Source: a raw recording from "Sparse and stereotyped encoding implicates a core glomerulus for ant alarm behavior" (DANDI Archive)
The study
The authors image odour-evoked calcium signals in the antennal lobe, the brain's first smell centre, of living clonal raider ants (Ooceraea biroi). They give alarm pheromones, general odorants or paraffin oil (negative control) to ask how alarm pheromones are represented across glomeruli and how alike this is between individuals.

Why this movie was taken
It is one of many recordings in that collection, not chosen for what it shows, and may be uneventful. A worker 98-104 days into adulthood received 12% 4-methyl-3-hexanol, an alarm pheromone, from 2.3 to 7.3 s. Olfactory sensory neurons express GCaMP6s (brighter when calcium rises; ObirOrco-QF2, 15xQUAS-GCaMP6s). Two-photon imaging of the right antennal lobe; up is lateral, right is anterior, though the picture may be rotated or mirrored. Left panel: fluorescence, dim planes brightened. Right panel: largest dF/F among planes against the first two volumes, black 0% or less to white +224%; falls are not shown. Maximum projection of 8 planes, 15 µm apart (35-140 µm deep), so depth is lost. Sideways movement was corrected; drift in depth or tissue movement can still cause speckle, patches or bright edges. Bleaching was not corrected. 40 volumes, about 1.2 s apart, 0-47.18 s; 0.385 µm per pixel.

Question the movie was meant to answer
Does calcium change in the antennal lobe around the odour, and if so where, when and for how long?

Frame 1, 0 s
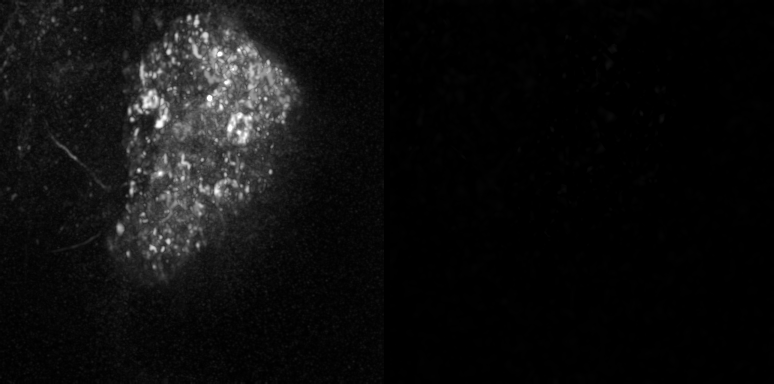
The antennal lobe is at rest here, about two seconds before the alarm pheromone arrives. Olfactory sensory neurons in the antenna send axons into this lobe, where they end in glomeruli, compact balls of synapses with projection neurons and local interneurons. In insects generally, neurons sharing a receptor tend to converge on the same glomerulus, so an odour is read out as a set of active glomeruli. Clonal raider ants have roughly 500 glomeruli. Odorant opens receptor–Orco channels, spikes travel to the axon terminals, and calcium entering there drives transmitter release and brightens GCaMP6s; the signal therefore reports sensory input, not the lobe's output.

Resting GCaMP6s fills the lobe as dense puncta and a few bright rings, probably axon terminals and varicosities, with some rings perhaps marking the rims of glomeruli where sensory axons end. Brightness at rest mixes expression level, axon density and resting calcium, so the bright spots are not necessarily active. A few thin labelled fibres lie outside the lobe. The nearly empty dF/F map is expected, since this volume is part of its own baseline. The experiment asks whether 4-methyl-3-hexanol recruits a few glomeruli or many, and whether calcium outlasts the five-second pulse.

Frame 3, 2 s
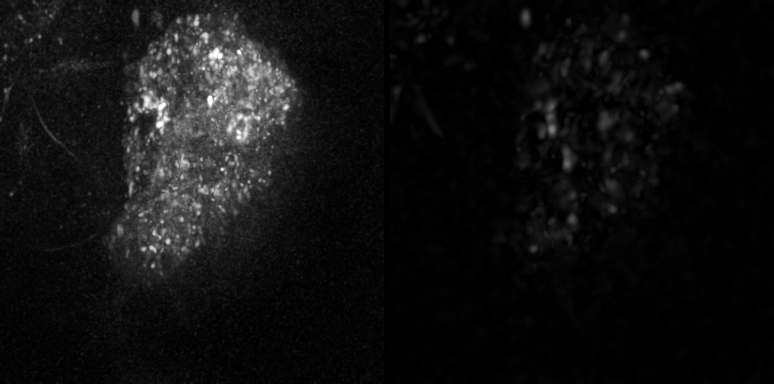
The brain has probably shifted in the head around odour onset, and no glomerulus can yet be called active. The lobe was steady through the first two volumes. In this one, taken at about 2.4 s and so right at the start of the pulse, a bright ring of terminals opens up, another dims and the lower ring fades. The thin fibres outside the lobe are displaced or replaced by others, and a spot beyond its border brightens. Calcium entry into axon terminals would brighten structures in place, not swap them, so the tissue has probably moved in depth or deformed.

The weak dF/F patches scattered across the lobe, and also on those outside fibres, fit this mismatch with the baseline. A small early rise in some terminals could be hidden among them. In other trials with this odour at the same strength, in this ant and two others, clear glomerular signals start only some 4-5 s after the valve opens, and a smaller shift accompanies its opening. So this movement more probably follows the change in airflow, or is spontaneous, than a reaction to smelled pheromone. Sustained, compact, glomerulus-sized signals would be stronger evidence of sensory input.

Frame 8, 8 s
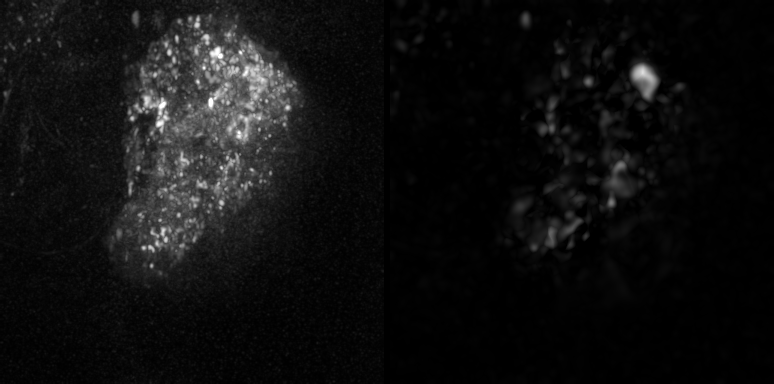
Two glomerulus-sized groups of sensory axon terminals have probably begun to take up calcium, the first convincing sign of sensory input. For most of the pulse, the lobe shows only weak, branching or speckled dF/F, which probably still reflects shifted tissue, as the fibres outside it keep fading. Near the pulse's end (7 s), two patches rise together above this scatter, about 37 µm apart in the half of the lobe away from those fibres. The one nearer the lobe's broad end climbs from about 33% to 111% by 8 s, becoming compact and intense without any abrupt shift of the lobe.

The other, toward the narrow end, reaches about 47%. It is weaker, but it too is probably an active glomerulus: a repeat trial in this ant and trials in two other ants show a similarly placed pair. Patches at the narrow end itself are less certain.

The rise starts about 5 s after the valve opens. The same lateness in the other trials argues against spontaneous activity and suggests slow odour delivery or gradual receptor recruitment. An offset response is less likely, since one other ant's rise begins before the pulse ends. At 0.75% this ant shows no such pair, so airflow alone is an unlikely cause. The input looks sparse, as in earlier ant recordings (PMC11265976).

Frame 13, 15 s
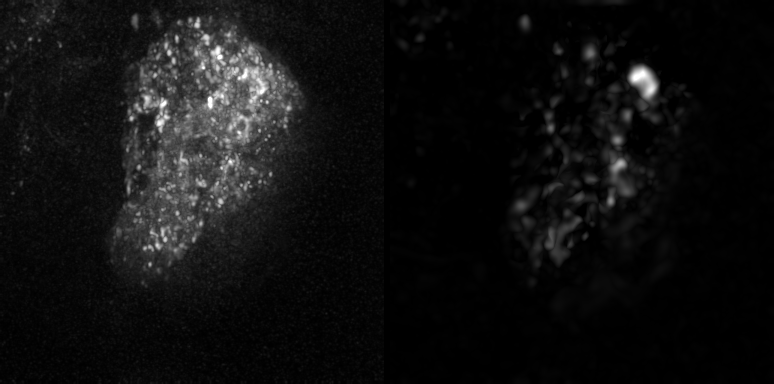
The strongest glomerulus-sized group of sensory terminals keeps its calcium high long after the nominal odour offset. Its signal climbs further to about 165% by 10-11 s, then eases only to about 150% by 15 s, so the 8 s level was not its peak. The terminals form a bright, curved band in the fluorescence too, about 13 by 9 µm, consistent with sensory axons along part of a glomerulus's rim.

GCaMP6s signals from brief firing fade in about a second (about 0.7 s in mouse sensory neurons, PMC5898788), so the indicator alone is unlikely to explain a plateau this long. Lingering odour, prolonged receptor-neuron firing or slow calcium clearance probably contributes; in fruit flies, calcium in receptor-neuron axons can also outlast an odour (PMC5960692). The patch stays compact and in place, and one like it lights up in a repeat trial, so a lasting tissue shift is unlikely, while the weak signals at the lobe's narrow end keep changing shape.

The second patch, toward the narrow end, strengthens to about 80% at 12 s and holds near 70% to 15 s. Its stable position, well above the surrounding scatter, supports a second active glomerulus. Strong input still looks sparse.

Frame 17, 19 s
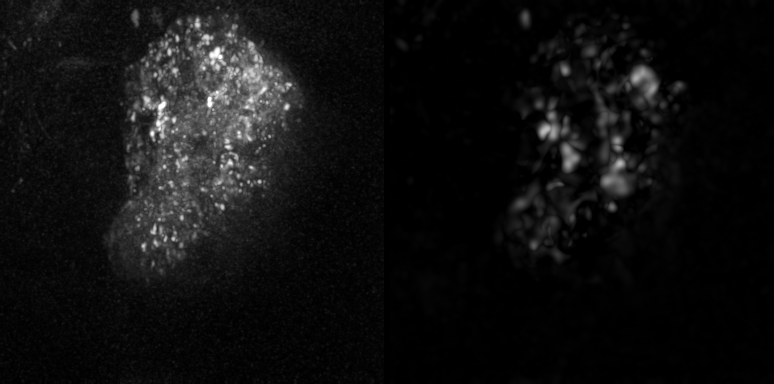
The most strongly activated glomerulus is now losing calcium: its terminals' dF/F falls from about 150% to 90% between 15 and 19 s, about 8-12 s after odour offset, and the curved band they formed in the fluorescence fades. The patch keeps its place and outline while it dims, which fits falling receptor-neuron firing and calcium being pumped out of the terminals. This decline is slower than GCaMP6s decay alone, so input is probably tapering rather than stopping abruptly.

The second patch, toward the narrow end, does not follow. It holds at roughly 65-80% throughout, and its rounded lower part is fullest at 19 s. A glomerulus that stays up while its neighbour declines argues against bleaching as the sole cause and suggests different time courses. In a repeat trial of this ant the same two sites diverge in the same way, although slow drift in depth could still contribute to the changing outline.

Near the opposite border, one spot appears by 17 s and, at 19 s, strengthens as a neighbouring patch brightens abruptly. Fluorescent puncta rearrange across the lobe then, so tissue movement is likelier than late recruitment of new glomeruli.

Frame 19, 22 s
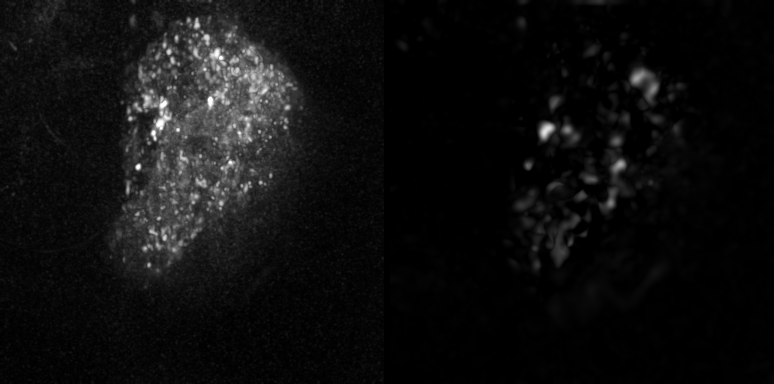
The most strongly activated glomerulus goes on losing calcium but still holds a clear signal about 15 s after odour offset: its dF/F falls by about a quarter from 19 to 22 s, much the same fractional rate as before. The brain then moves abruptly between 21 and 22 s. Puncta rearrange, the narrow end's rounded outline and the spot outside the lobe fade, and much of the weak central dF/F disappears at once. Terminals across many glomeruli would be unlikely to clear calcium together within one volume, so most of that central signal was probably displaced tissue. The main patch keeps its place and curved shape through the jump, which strengthens the case for a real response.

The second patch drops from about 75% to 44% by 21 s, already before the jump, and its rounded lower part dims further with it. Some of its terminals may be clearing calcium, but the surrounding tissue moves too much to separate this from displacement. Its earlier plateau, seen in steadier tissue, remains good evidence of activation.

Near the opposite border, one spot intensifies by 21 s, before the jump, and remains bright after it. Late calcium entry is possible, but it lies beside very bright resting puncta, where small displacements produce false rises.

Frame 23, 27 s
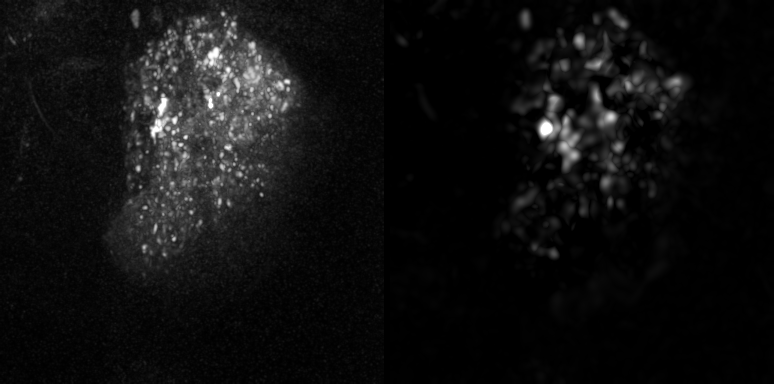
The most strongly activated glomerulus is probably still slowly clearing calcium until 25 s, about 18 s after odour offset: its curved patch dims gently from 22 to 25 s without changing place or shape. A slow tail like this fits weak residual receptor-neuron firing or slow calcium removal, although bleaching could contribute.

The brain then moves again between 25 and 27 s, more disruptively than before. Puncta rearrange across the lobe, and many irregular dF/F patches appear at once while the main glomerulus's curved patch breaks into fragments. Terminals in many glomeruli could in principle fire together, but that would brighten existing puncta rather than rearrange them, so displacement is likelier than a late wave of input. The broken patch therefore does not show that its calcium suddenly cleared.

The spot near the opposite border stays bright through 25 s, then intensifies in this jump. That favours displaced bright puncta for its latest rise, without explaining its earlier persistence.

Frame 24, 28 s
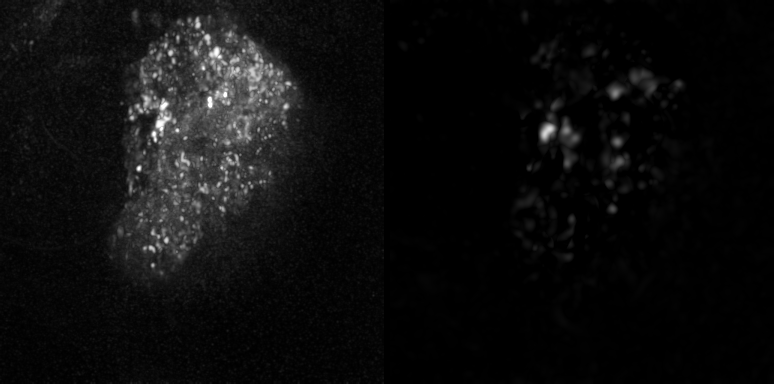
The brain moves again and partly reverses the 25-27 s displacement, and most of the widespread dF/F that appeared then is gone by 28 s. GCaMP6s in sensory terminals could lose some signal within a second, but puncta rearrange again across the lobe as the patches vanish, and the narrow end fills out in the fluorescence. That favours returning tissue over many glomeruli clearing calcium together, and supports the earlier reading that no late wave of input occurred.

Near the border where the most strongly activated glomerulus lay, a dim, compact patch stands out again from the fragments. Its terminals may keep some residual calcium about 21 s after odour offset, but a changed shape and neighbouring patches make this uncertain.

The spot near the opposite border dims and changes from round to curved, still beside very bright resting puncta. Its shape change with the movement confirms that displacement contributes, although raised calcium there cannot be excluded.

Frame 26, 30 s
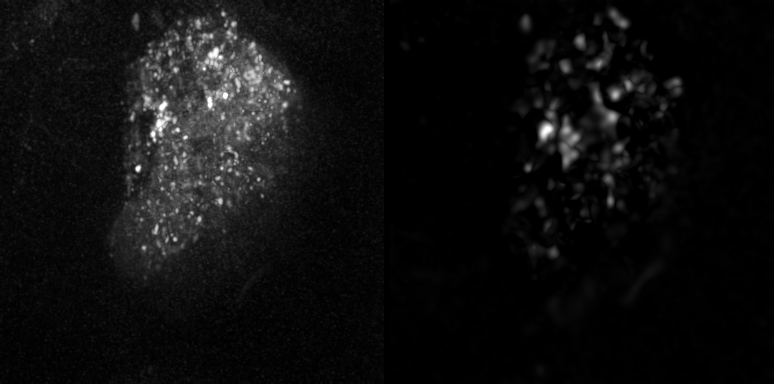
The brain is moving again, undoing the partial return seen by 28 s, so the lobe's sensory input can hardly be read over this interval. Weak dF/F patches spread by 29 s and become more numerous by 30 s, while puncta rearrange, the narrow end dims and a faint fibre appears outside the lobe beyond it. Calcium entry would not bring a new fibre into view, so displacement explains this better than another wave of receptor-neuron firing, now about 22 s after odour offset.

A branching central patch appears at 29 s and strengthens by 30 s. Its curved edges could follow the borders between glomeruli, but its onset with the movement makes it weak evidence of activation.

The patch where the most strongly activated glomerulus lay breaks into small, ring-like fragments, so any residual calcium there can no longer be judged. The spot near the opposite border brightens at 29 s and eases by 30 s, again probably largely displacement.

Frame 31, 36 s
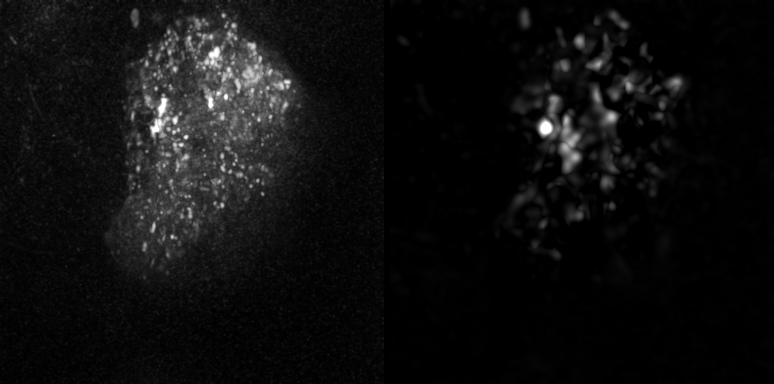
The brain keeps shifting between positions, so most of the spread-out dF/F still says little about sensory input. The central branching patch weakens by 31-33 s and returns by 35-36 s, while the fibre beyond the narrow end disappears, briefly returns at 34 s and vanishes again. This reversibility supports displacement over repeated recruitment of the same glomeruli.

The spot near the opposite border behaves differently: it grows more compact and intense to about 34 s and stays bright, with little change of place as the surrounding signal fluctuates. A late rise of calcium in those terminals, some 25 s after odour offset, is possible. It coincides with the very bright resting puncta, however, so a lasting small displacement could produce the same signal. The elongated patch beside it also keeps its outline and strengthens by 36 s, with the same ambiguity.

The curved patch of the glomerulus that responded most strongly does not re-form, so its recovery cannot be timed.

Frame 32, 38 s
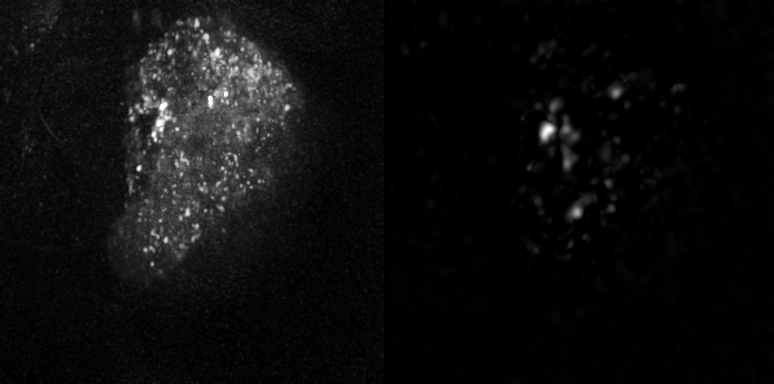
The brain has probably shifted back toward its baseline position, which makes the lobe easier to read. The central branching patch and most of the scattered dF/F vanish together by 38 s, while puncta rearrange and a small ring of them becomes clear in the lower half, possibly the rim of a glomerulus. Joint loss with rearrangement again favours displacement over many glomeruli clearing calcium at once.

No strong curved patch reappears where the most strongly activated glomerulus lay; its site reads only about 5%. The tissue now resembles its starting state about as closely as it did at 17-22 s, when the patch was plain, so its terminals have probably cleared most of their calcium by now, about 30 s after odour offset. A small local displacement could still hide a weak remainder, and dimming of the recording would make the fall look a little more complete. The second patch's site is near baseline too.

The spot near the opposite border stays bright but turns from round to wedge-shaped, and the elongated patch beside it dims and divides. This repeats their behaviour at 28 s and weakens the case for late calcium entry there. Toward the narrow end, a faint patch brightens in place; because it does so with the movement, it is poor evidence of new sensory input.

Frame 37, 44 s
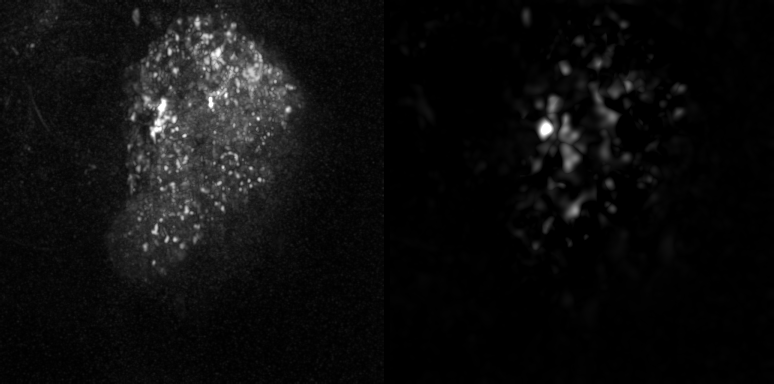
The brain probably leaves its 38 s position again, so no new sensory input can be read with confidence. By 39 s the central branching patch returns, together with scattered weak dF/F, a spot beyond the lobe's border and a thin fibre outside it. Receptor-neuron firing could brighten terminals, but the linked return of signals inside and outside the lobe fits displaced tissue better.

The spot near the opposite border follows part of this movement: it dims and turns wedge-shaped at 41 s, as the central patch and outside fibre weaken, then becomes compact and intense by 42-44 s as they recover. This covariation strengthens the displacement reading, although some raised calcium in those terminals remains possible. The patch toward the narrow end shrinks after 38 s and regains its elongated shape at 44 s, so it is not a steady response either.

The most strongly activated glomerulus shows no clear curved patch, about 36 s after odour offset. Its site stays within the surrounding scatter (7-13%) as the tissue moves, so its calcium has probably returned close to baseline.

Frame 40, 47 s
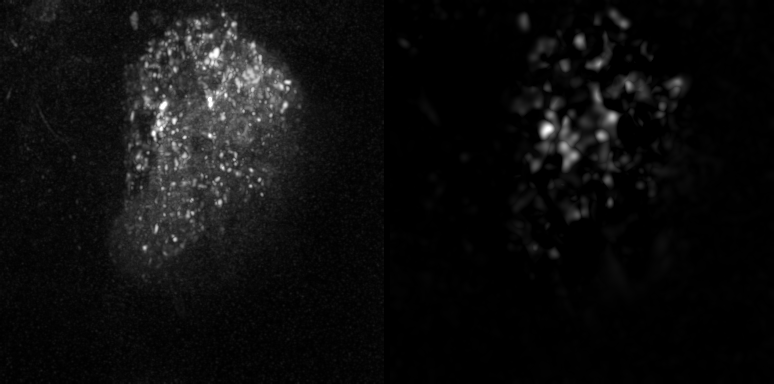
The brain shifts back and forth to the end of the recording, so the last scattered dF/F is poor evidence of renewed sensory input about 40 s after odour offset. Central patches weaken at 45 s, return at 46 s and spread by 47 s, while puncta toward the narrow end thin out. The spot near the opposite border is compact at 44 and 46 s but irregular at 45 and 47 s, and the fibre outside the lobe changes shape in step. This pairing again points to displacement, without excluding some raised calcium.

A small patch brightens by 46 s near the border on the side of the most strongly activated glomerulus, but its curved band does not re-form, so this is not convincing reactivation.

Overall, two glomerulus-sized groups of terminals probably took up calcium from near the pulse's end. The stronger peaked at 10-11 s, had halved by about 20 s, stayed visible to at least 25 s and was probably near baseline by 38 s. The weaker held its level to about 19 s. The pair recurs in a repeat trial of this ant and not at 0.75%, which favours an odour response, though without its paraffin-oil control odour specificity is unproven.

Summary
Olfactory sensory neurons carry odour information from the antenna to glomeruli in the antennal lobe. Their spikes let calcium into the axon terminals, which brightens GCaMP6s and triggers transmitter release, so the signal reports the lobe's input. The lobe was quiet at 0 s, and tissue then shifted around odour onset (2.4 s). Two glomerulus-sized groups of terminals, about 37 µm apart in the half of the lobe away from the outside fibres, probably began taking up calcium together at about 7 s. The stronger was intense by 8 s, peaked near 165% at 10-11 s, eased only slightly to 15 s, then decayed with a time constant of about 9 s and stayed visible to 25 s. The weaker, toward the narrow end, reached about 80% at 12 s and held near 70% to 19 s, then dropped as the tissue moved. From 25-27 s the brain shifted repeatedly between positions. Puncta rearranged and fibres outside the lobe came and went as scattered dF/F rose and fell, so displacement explains most late signal better than new receptor-neuron firing.

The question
Yes, probably: calcium rose in two glomerulus-sized regions and in few, if any, others. The rise began late in the pulse, around 7 s. In the stronger region it had halved by about 20 s, was clear to at least 25 s (18 s after offset) and was probably near baseline by 38 s, when the brain lay closer to its starting position. The weaker region's recovery is less certain. The 0 s and 15 s frames show the contrast best; the 27, 36 and 47 s frames show mainly displaced tissue, so weak or late responses could be hidden. A repeat trial of this ant shows the pair at the same sites and time, two other ants show a similar pair, and this ant at 0.75% shows neither. That makes an odour response likely and movement or spontaneous activity unlikely as its cause. A paraffin-oil trial of this ant is still needed to prove it. Sparse activation agrees with earlier recordings from this species (PMC11265976).

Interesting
1. The two glomeruli's calcium outlasted the pulse with different time courses: one decayed from 15 s while the other held to 19 s, and they diverged similarly in the repeat trial. Prolonged receptor-neuron firing could extend an alarm signal, and fruit-fly receptor axons also show calcium outlasting an odour (PMC5960692), but lingering odour or slow calcium clearance could do the same. I am fairly confident in the persistence, moderately in the difference, not in the cause. Measuring odour with a photoionisation detector while recording from the antenna would separate these.

2. The first brain shift coincided with odour onset, about 5 s before either glomerulus responded, so it was probably not a reaction to the pheromone smelled through them. Airflow or spontaneous muscle activity is likelier; smaller shifts at the same moment in other trials favour airflow. The movement is fairly certain, its cause is not. Filming the body during repeated odour, paraffin-oil and no-flow trials would test it.

3. The strong response formed a curved band, some resting puncta formed rings, and in another ant the strongest response lit up as a ring. Sensory terminals may concentrate at glomerular rims, leaving the cores to other neurons. I have moderate confidence, because the projection hides depth. High-resolution stacks with a synaptic marker and labelled projection neurons would test it.

